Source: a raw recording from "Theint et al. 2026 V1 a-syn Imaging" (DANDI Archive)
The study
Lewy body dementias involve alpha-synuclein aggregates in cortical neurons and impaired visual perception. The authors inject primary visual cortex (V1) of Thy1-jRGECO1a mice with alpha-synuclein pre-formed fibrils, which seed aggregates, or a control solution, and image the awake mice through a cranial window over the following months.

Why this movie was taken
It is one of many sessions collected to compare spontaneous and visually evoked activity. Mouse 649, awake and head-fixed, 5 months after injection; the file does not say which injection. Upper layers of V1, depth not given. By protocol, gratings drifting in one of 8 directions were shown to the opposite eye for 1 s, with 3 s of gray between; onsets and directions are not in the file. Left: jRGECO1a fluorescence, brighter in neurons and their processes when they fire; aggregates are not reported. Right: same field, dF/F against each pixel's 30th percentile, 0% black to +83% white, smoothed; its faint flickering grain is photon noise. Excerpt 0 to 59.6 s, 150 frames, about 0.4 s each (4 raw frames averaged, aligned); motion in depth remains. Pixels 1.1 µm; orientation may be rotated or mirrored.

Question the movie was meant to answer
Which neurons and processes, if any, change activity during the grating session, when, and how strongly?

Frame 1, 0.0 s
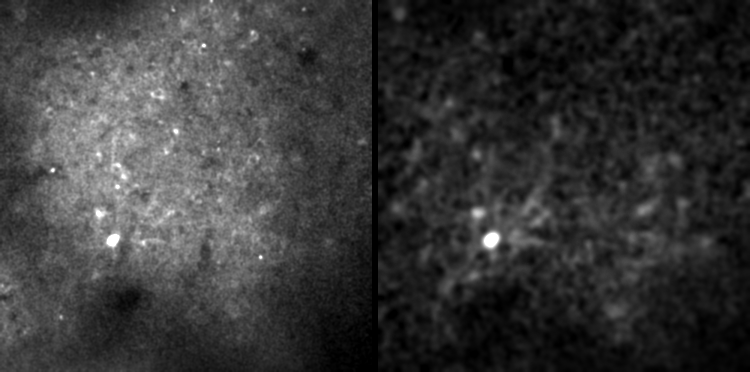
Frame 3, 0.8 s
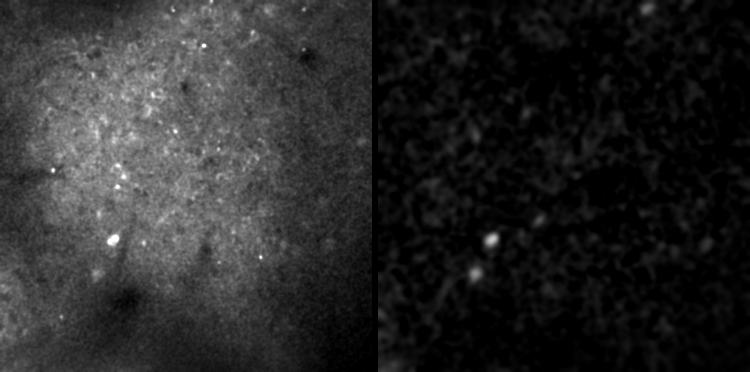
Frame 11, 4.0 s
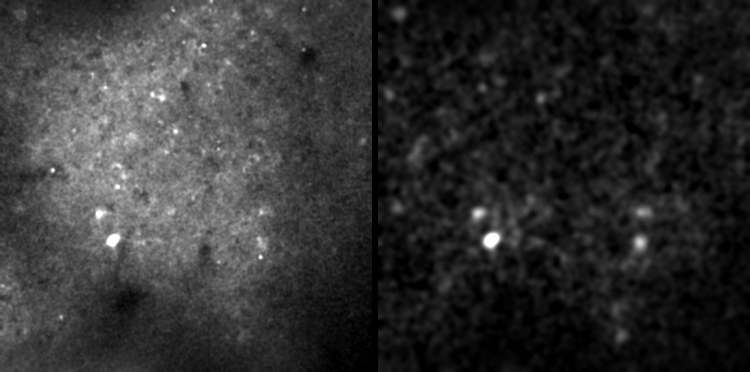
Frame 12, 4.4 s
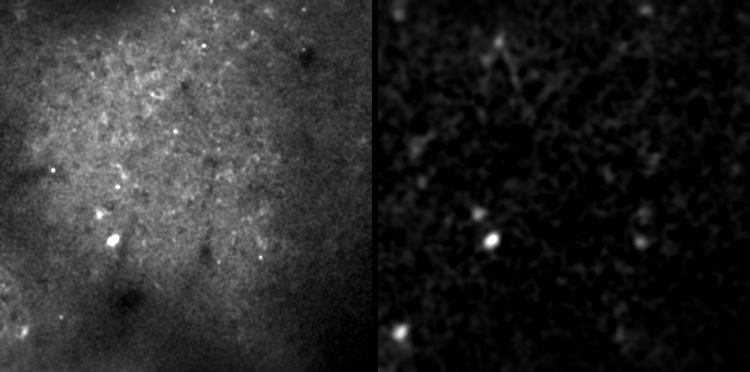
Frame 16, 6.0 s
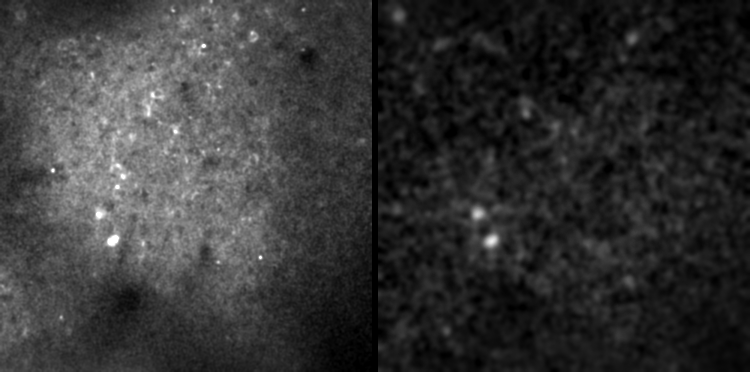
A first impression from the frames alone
Ring-shaped soma and neuropil rise at one fixed phase of the 4 s trial cycle. Notes and frames: the ring-shaped soma's strong rises (18.4, 26.4, 30.4, 38.4, 42.4, 50.4 s) are all whole multiples of 4 s apart. The summary measures it as highest or joint-highest at that phase in all 15 cycles, with neuropil up about 5% in 14 and almost no such rhythm in this mouse's dark sessions. Known: V1 neurons respond to gratings, with amplitude depending on direction, which would give fixed timing with varying size. Inference: this would be retained visual responsiveness five months after injection. However, the same tissue section also returns at this phase, so a stimulus-locked startle, running or pupil response that shifts the brain in depth is a strong rival. Either way the tissue or animal appears to follow the trial clock.

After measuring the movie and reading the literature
Visual cortex cells follow the grating clock
In this mouse one round cell, a modest share of the other bright spots and the tissue between them brighten about every 4 seconds, matching the schedule of the moving stripes, much as ordinary visual cortex is expected to do.

What could not be tested comes first. Grating onsets, directions, behaviour, depth and injection are not in the file. The claim is therefore that the signal follows the 4 s trial period, with vision as the likely but inferred cause.

The ring-shaped soma does follow it. Its locally subtracted signal peaks in the same 1.2 s window in 14 of 15 cycles, 12 of 15 once local neuropil is also regressed out, and locks in both halves of the clip. It does not lock at six other periods. The neuropil rises in 14 of 15 cycles by about 5%. The immediate neighbour and the brightest soma do not lock significantly.

The wider population follows more modestly than first counted. Before correction 38 of 120 sites lock; removing whole-field brightness leaves 30, of which 12 pass a 5% false discovery rate. In the dark, the two sessions of this mouse give none at that rate, and of 24 locked sites matched to the same field at three months, one locks. The matched ring soma does not. Among other grating mice, 408 repeats clearly (21 of 120 at that rate), 341 only partly and 866 not. In 341 the pattern of responses repeats after eight trials and, more weakly, four, as tuned cells would do if directions ran in order. Mouse 649 shows no such repeat.

A stimulus-locked depth shift was the main rival. Image similarity, lateral position and nine steady puncta do not follow the cycle, and a 0.5 px blur injected at the response phase would have been detected in the puncta. That rules out defocus better than true axial motion. Two measurements went the other way: contrast relative to mean brightness is locked (p=0.018), which added background light can explain, and regressing on whole-image components removes the soma's locking, although those components are locked themselves and probably contain other responding cells.

The neuropil is less clean. Part of its rise is additive and reaches dim tissue, as screen or out-of-focus light would. A field-wide dip of about 4% follows; gratings lower calcium-insensitive GFP by hemodynamic occlusion, so that is a likely, untested cause.

Averaging and excerpting are unlikely sources, since dark movies processed identically show no rhythm. The nearest opened paper reports tuned grating responses in Thy1-jRGECO1a V1, and neuropil responses are also published. The source paper could not be read; its record describes this measurement. 'Retained' responsiveness is not shown. The result is real, expected and of low interest.

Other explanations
1. Stimulus-locked depth shift (about 5% for the soma, 10-15% for the neuropil). Against: image correlation, lateral shift and puncta are not locked. The puncta gauge now has a positive control: a blur of only 0.5 px injected into bins 5-6 is detected (-2.2/-4.4%, p=0.0005). That calibrates defocus, not true axial motion, which could bring a different cell section without blurring the puncta; the puncta also share little signal (r=0.007). For: whole-image component regression removes the ring's locking (p=0.29-0.78); those components are 4 s-locked and probably hold other evoked cells, so this cannot decide.
2. Screen light leak or out-of-focus light (a minor part of the 649 neuropil rise; probably most of the 866 rise). For: additive part p<0.001 in all four grating movies and not in the dark. Against for the soma: local subtraction cancels it.
3. Stimulus-evoked arousal, running or pupil change (about 7-10% as the main cause). Untestable without behaviour; sparse locking, and the ordered repeat in 341, argue against.
4. Chance or intrinsic 4 s rhythm (<1%): not at other periods, not in the dark.

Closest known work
Nearest opened: PMC6181368 (passages read): Thy1-jRGECO1a mice, V1 layer 2/3, gratings in 8 directions, about half of cells responsive with tuned responses. Same indicator, promoter and type of stimulus; differs in light anaesthesia and no fibril or control injection. Nothing of principle is left as new; only the individual mouse and its unknown injection differ. 
PMC5519560 (passages read): V1 neuropil responds to drifting gratings more reliably than single cells; differs in indicator (OGB, GCaMP6s). 
PMC12119086 (passages read): gratings lower GFP fluorescence in V1 two-photon imaging through hemodynamic occlusion. Resembles the dip; differs in a calcium-insensitive green protein. 
PMC12058711 (opening read): reduced visually evoked fMRI in alpha-synuclein transgenic mice; different model and method. 
PMC8643497 (abstract in search only) and PMC7318612 (abstract in search only): not opened.

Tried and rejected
Chance: rejected by six control periods, rotation nulls, split halves and FDR. Whole-field gain creating false locked sites: partly true; regression cut sites from 38 to 30 in 649, 46 to 35 in 408 and 61 to 22 in 341. Lateral motion: not locked. Defocus: not seen with a gauge that detects 0.5 px injected blur. Whole-image component regression: went against the reading, judged undecidable. Direction repeat: positive in 341, not in 649 or, at lag 8, in 408. Projection, averaging, excerpting: one plane, no projection. Ten averaged frames equal exactly 4 s, so aliasing was considered, but the dark movies averaged the same way show none. Alignment is rigid and at most 1 px. The 60 s excerpt locks in both halves. The display clips 5% of ring pixels, which can only compress peaks. I measured the fluorescence panel, not the dF/F panel. First motion run crashed. Screen-leak search found nothing relevant.

